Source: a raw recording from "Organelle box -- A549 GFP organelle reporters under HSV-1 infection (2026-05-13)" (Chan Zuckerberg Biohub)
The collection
Live human lung adenocarcinoma cells (A549), each well carrying one GFP-tagged organelle marker, were filmed uninfected or with mCherry-tagged herpes simplex virus 1 (HSV-1) added at MOI 3. For this marker there are 16 infected fields (well C4) and 9 uninfected fields (well D4). Fields of one well may overlap and are not independent replicates.
This movie: one field of infected well C4, in four panels. Top left: GFP-tagged EEA1, marking early endosomes, as the archive's maximum projection, which may not span the whole cell depth. Top right: label-free phase, reconstructed from brightfield, one plane. Bottom left: the virus's mCherry, which fills infected cells, one plane. Bottom right: Hoechst (DNA), one plane. Spinning-disk confocal, 0.352 µm per pixel. Eight frames, at 0, 3, 6, 9, 12, 15, 18 and 21 h after virus was added; cells can move, divide or detach unseen between frames. Fluorescence is shown at fixed contrast with gamma 0.7, and the brightest parts can saturate. Bleaching, drift and focus are not corrected. The field was not chosen for what it shows.

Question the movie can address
What happens, if anything, to the EEA1 signal, cell shape, viral mCherry and nuclei over 21 h, and how does this compare with uninfected fields?

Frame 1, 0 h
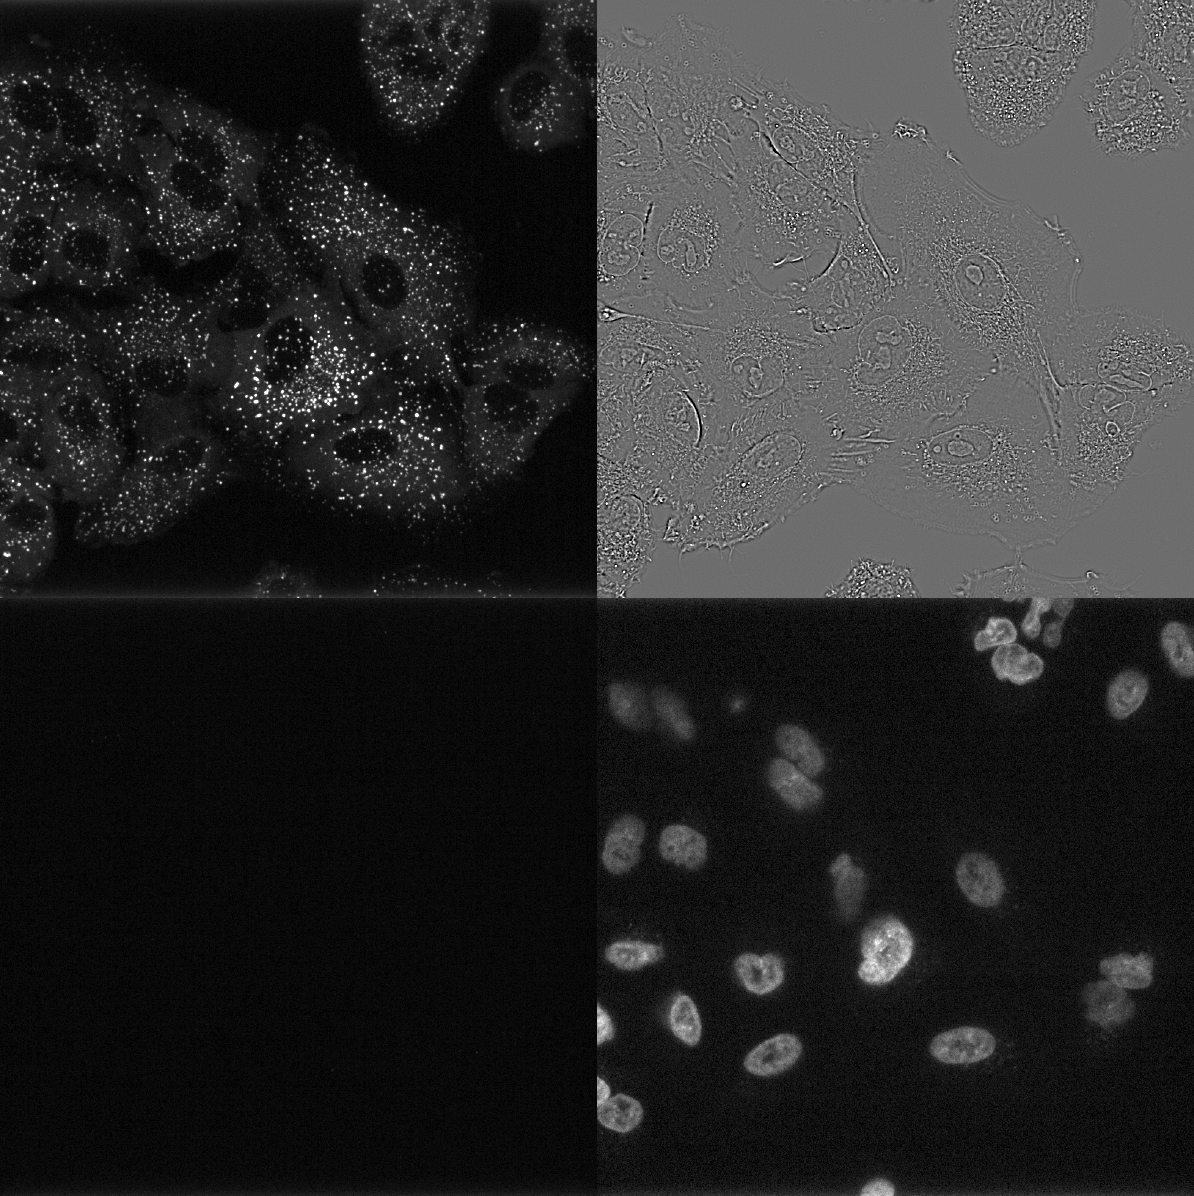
These A549 cells are an epithelial line whose early endosomes sort cargo newly taken in from the surface. In cells generally, EEA1 is recruited from the cytosol to these membranes by Rab5 and the lipid PI3P, and it tethers vesicles so that they fuse. Each GFP spot is therefore an endosome or a small cluster, and the fainter haze that spares the nuclei is probably unbound cytosolic EEA1. HSV-1 can enter by fusing at the plasma membrane or after endocytosis, depending on the cell type; its DNA then replicates in the nucleus. The experiment asks whether infection changes the number, size or placement of endosomes as the cell is taken over.

At 0 h the cells look healthy and show no sign of infection. They lie flat with thin spread margins, form a loose island, and have clear nuclei with nucleoli. Endosomes are scattered through the cytoplasm as hundreds of separate puncta. One central cell has larger, brighter puncta crowded beside its nucleus, which is also the largest and brightest in Hoechst; it may simply express more tag or carry more DNA. Viral mCherry is absent, as expected before viral gene expression, so this frame cannot tell which cells have taken up virus.

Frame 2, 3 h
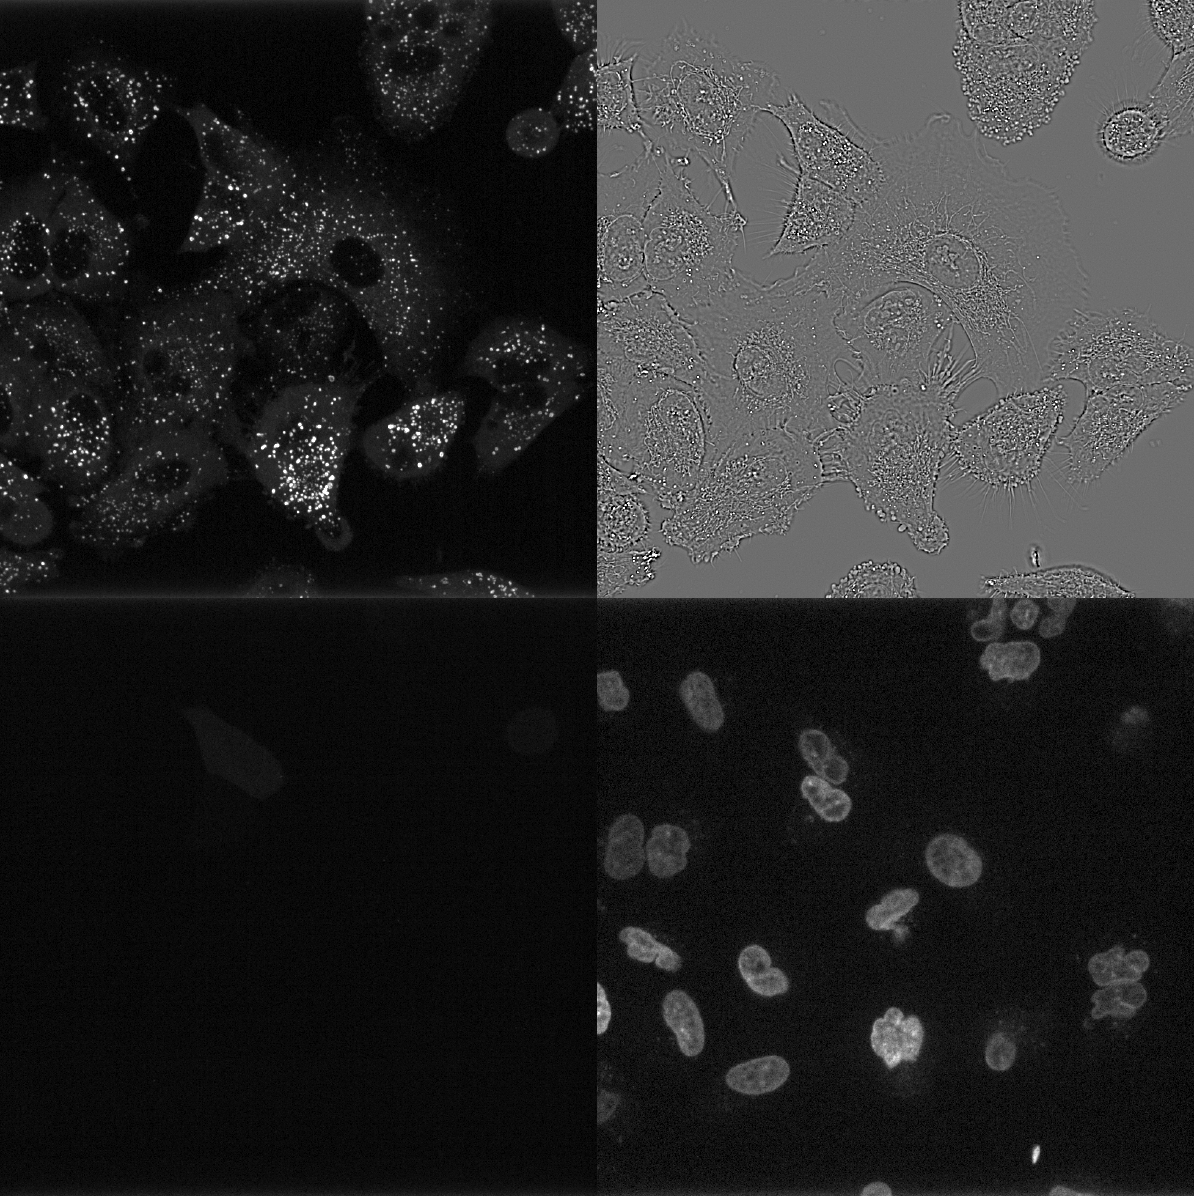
The first cells are beginning to express viral genes, and their nuclei are already being reorganised while other cells lose their spread shape. Viral mCherry is just detectable in one angular cell at the upper edge of the island and in a small cell beyond it that has rounded up. In the angular cell and the cell directly below it, Hoechst now outlines dark interior spaces, an early form of the chromatin displacement caused by growing HSV-1 replication compartments; such compartments merge and push chromatin outward from about 4 h in another cell line (PMC6832731). In the rounded cell EEA1 is mostly haze with few puncta, though a ball-shaped cell is hard to compare with a flat one.

Several cells without detectable mCherry have also contracted. The broadly spread cell at the lower margin is now compact, with retraction fibres where its edge was attached. The bright central cell has shifted and narrowed, and its nucleus has become lobed. Infection probably weakens adhesion or raises contractility before the reporter is visible, but ordinary motility could contribute. A large neighbour remains flat, so the change is uneven.

Endosomes persist as separate puncta in most cells. They look denser and brighter in the contracted cells, probably because the cytoplasm is thicker there; this does not yet show endosome enlargement.

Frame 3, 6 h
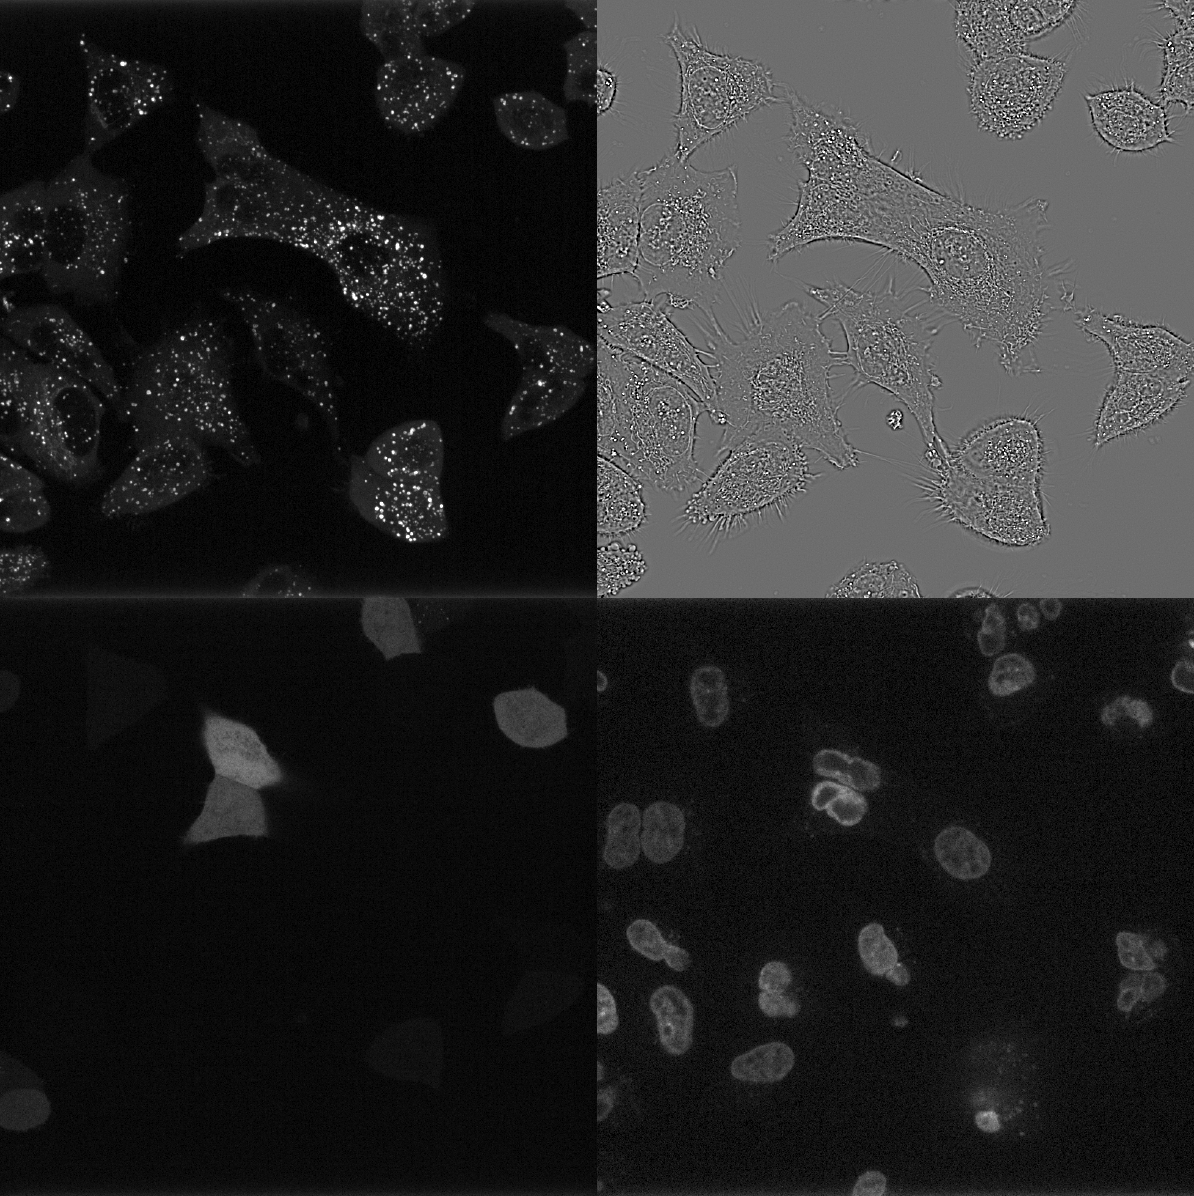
Viral gene expression is now well under way in some cells, and the earliest expressers are losing endosomal EEA1. mCherry has risen strongly in the angular cell and appeared clearly in the cell below it, with several others fainter. In that pair, the Hoechst rims seen at 3 h are sharper around dark interiors, the pattern expected as HSV-1 replication compartments grow and push host chromatin aside. The lower cell's many bright EEA1 puncta are now fewer and dimmer over a cytosolic haze, so EEA1 may be leaving endosomes. Loss of PI3P or Rab5 activity could explain this, but neither is measured.

The large flat cell has withdrawn its broad margin, leaving fibres, and gaps have opened in the island. It lacks detectable mCherry and its puncta are bright and crowded, so contraction and puncta loss are separable.

The rounded mCherry-positive cell has re-spread, so its 3 h rounding was reversible, not lasting infection damage. The cell with the largest puncta now abuts its neighbour. Only the neighbour has faint mCherry, with a sharp edge where they meet, so their cytoplasm has not mixed. Their nuclei are mostly missing from the Hoechst plane, possibly through focus.

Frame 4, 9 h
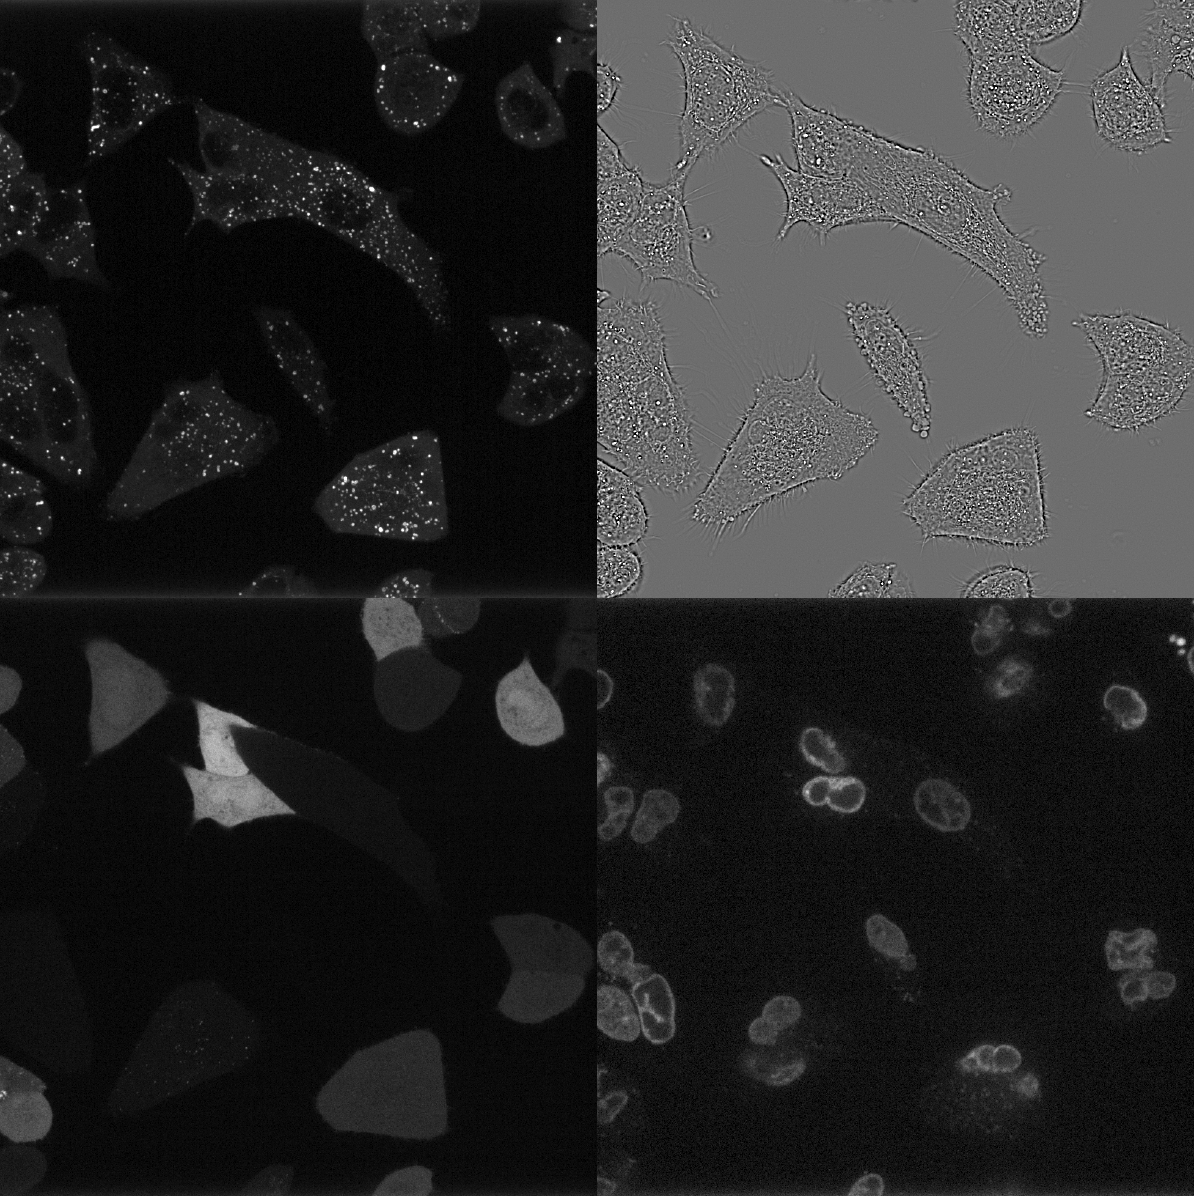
Viral expression has become visible in much of the population, though cells are at different stages; with virus added to all cells at 0 h, this is reporter catching up, not proof of spread. The two earliest expressers are brightest in mCherry, with marginated Hoechst and only small, sparse EEA1 puncta over haze. The large flat cell, now faintly mCherry-positive, has narrowed to a long process and its puncta are smaller and dimmer. Its contraction at 6 h therefore preceded detectable reporter and cannot be called independent of infection. EEA1 is probably leaving endosomes or endosomes are shrinking: detectable puncta per cell area are under half their 0 h density, while uninfected fields keep about nine tenths, so bleaching is a minor part.

Several neighbours have probably fused. The cell with the largest puncta and its partner, which differed in mCherry at 6 h, now share one outline, even mCherry and clustered nuclei with chromatin rims. In the broad lower cell, two cells separate at 6 h share one outline around two nuclei, with puncta still mostly in one half, as if mixing were recent. A multinucleate cell beside it has formed where a boundary was visible at 6 h. HSV-1 glycoproteins can drive such fusion, though tight overlap could look similar. The bright pair keeps sharp mCherry boundaries with the flat cell, so contact alone has not mixed their cytoplasm.

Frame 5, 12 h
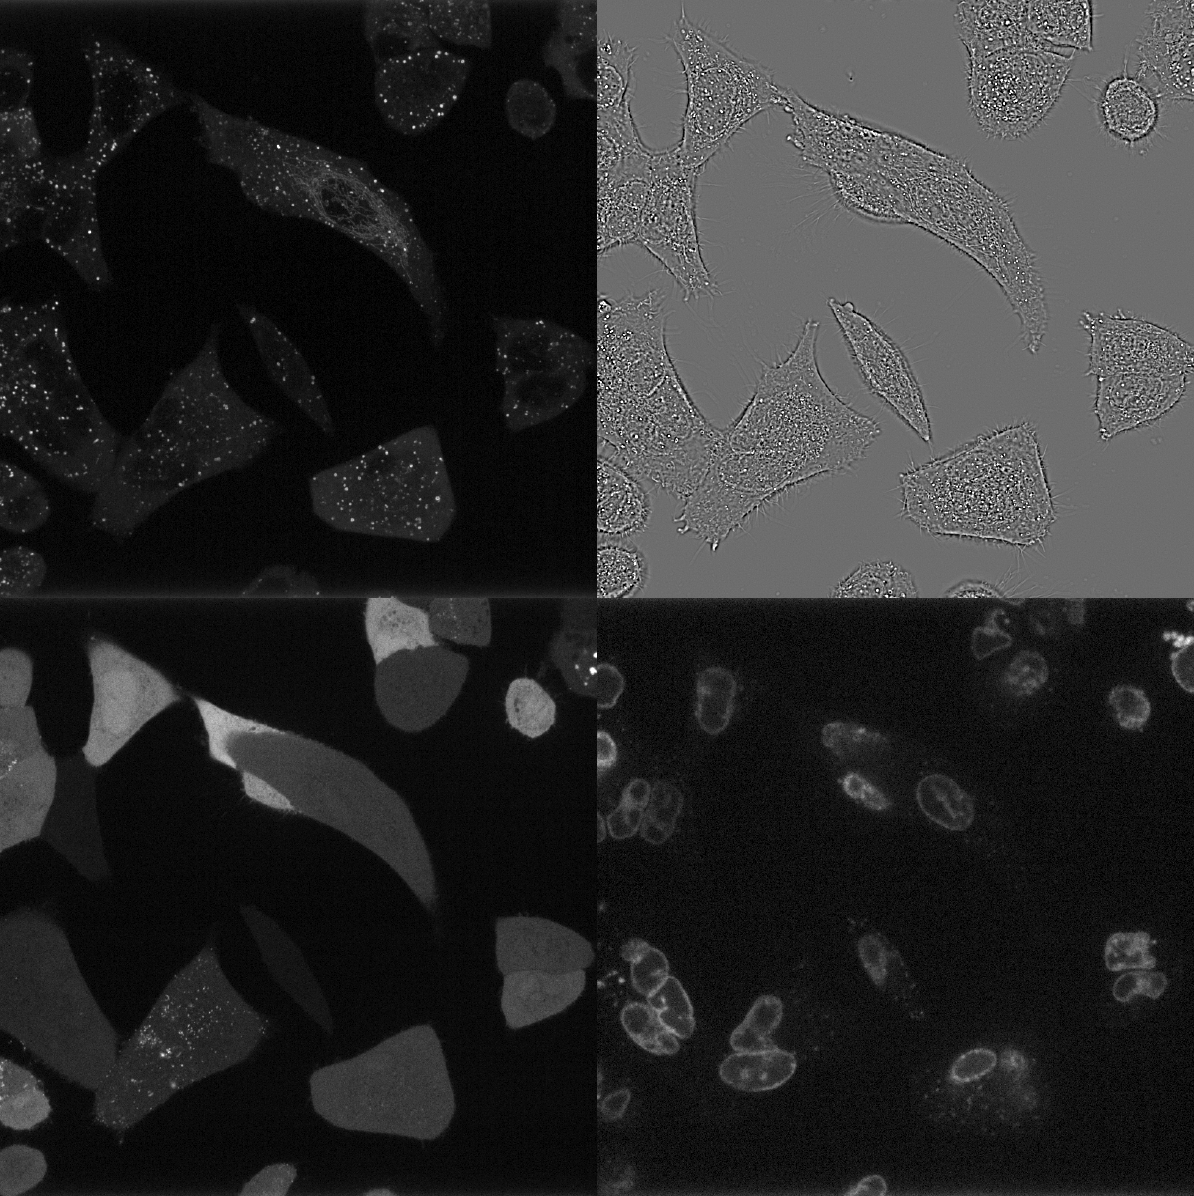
EEA1 is now changing its distribution, not just dimming. In the long, narrowed cell whose mCherry has risen clearly, much of the EEA1 signal forms fine filaments looping around the nucleus and running along the cell, with only small puncta among them. EEA1 could be coating tubulated membranes or collecting along cytoskeletal bundles, since the HSV-1 protein ICP0 can bundle and then disperse microtubules once it reaches the cytoplasm (PMC2882321); no second marker tells these apart. Bleaching cannot create such a network.

The slender spindle cell, now faintly mCherry-positive, keeps only about a third of the puncta it had at 6 h. Most of that loss was already present at 9 h, when its mCherry was not detectable, so puncta loss does not simply track reporter level. A small, bright cell outside the island has rounded and holds mostly EEA1 haze.

The earliest pair stays sharply bounded in mCherry from the long cell, so they remain unfused. The suspected fused four-sided cell still has one outline and even mCherry, with dimmer puncta.

The broad lower cell has gained many mCherry granules over a weak diffuse signal, probably endocytosed debris or lysosomal material, though viral assemblies are possible.

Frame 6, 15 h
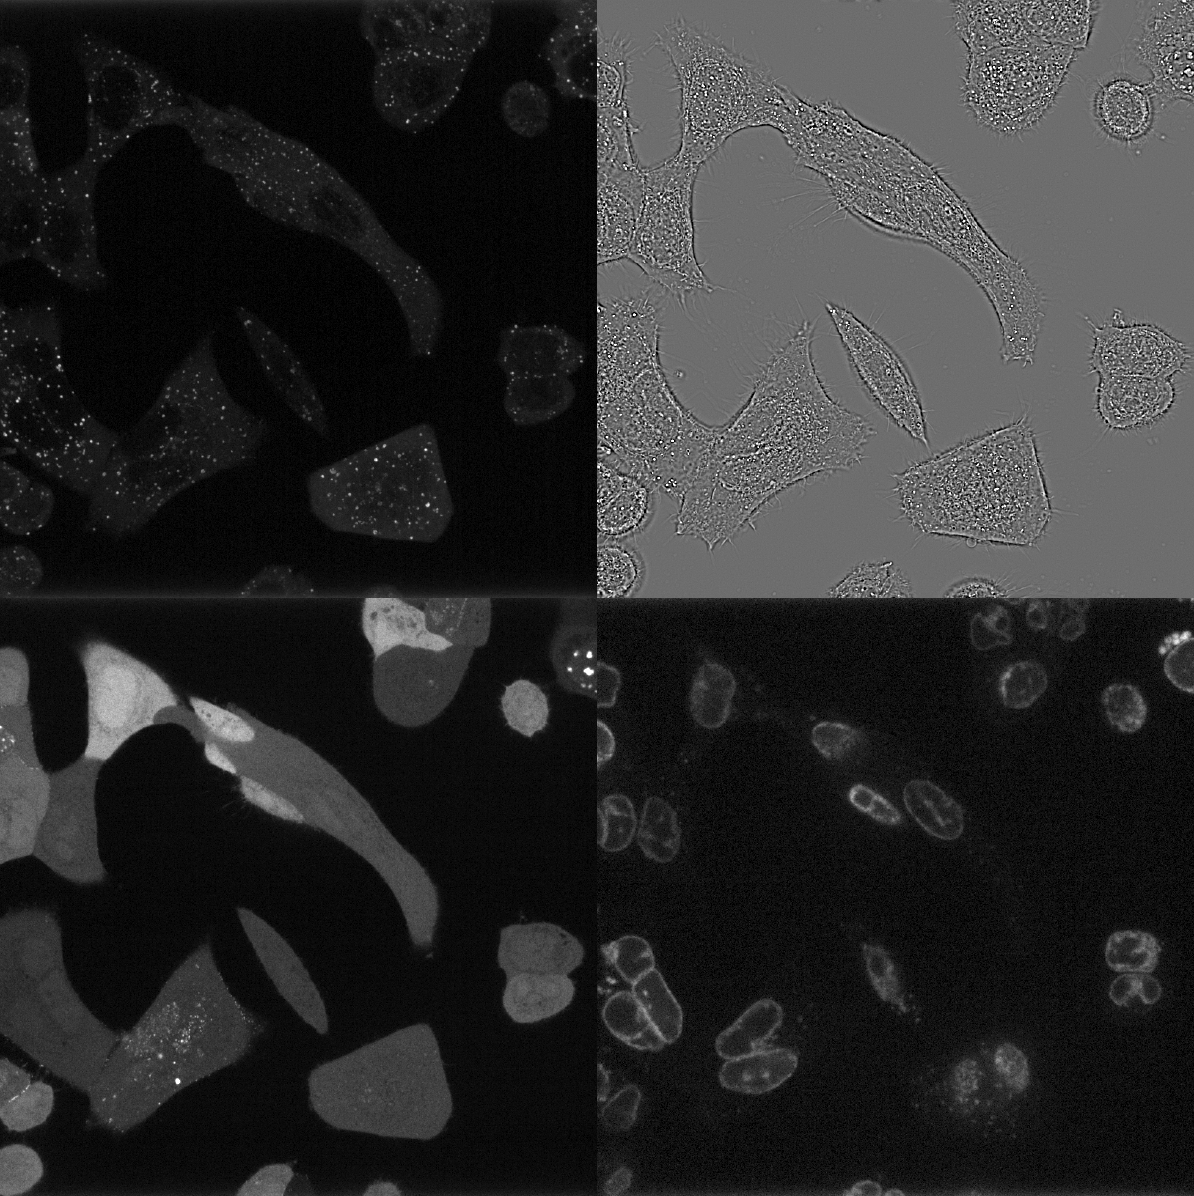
The filamentous EEA1 pattern has proved transient. In the long cell it has given way to small scattered puncta over haze, although mCherry has risen further. EEA1 therefore probably bound tubules or filaments only briefly, and the network is not a stable endpoint of infection. Whether the underlying structure broke down or EEA1 simply left it is unknown.

The long cell has also pushed a process past the upper early expresser to touch the triangular cell at the edge of the group, so infected cells can still move and extend. The brighter mCherry beside the long cell now appears as three separate patches with sharp edges in this plane, which fits overlap better than fusion.

Viral expression is catching up in late cells: mCherry has climbed in the spindle cell and in the cell below the triangular one. The triangular cell, faint at 6 h, is now as bright as the early pair, strongest in its nucleus. The four-sided lower cell keeps bright puncta despite clear mCherry, so endosome loss is not uniform. Several nuclei remain hollow with chromatin rims, consistent with continuing viral replication. In the broad lower cell, mCherry granules now cluster more around the nuclei, suggesting inward transport.

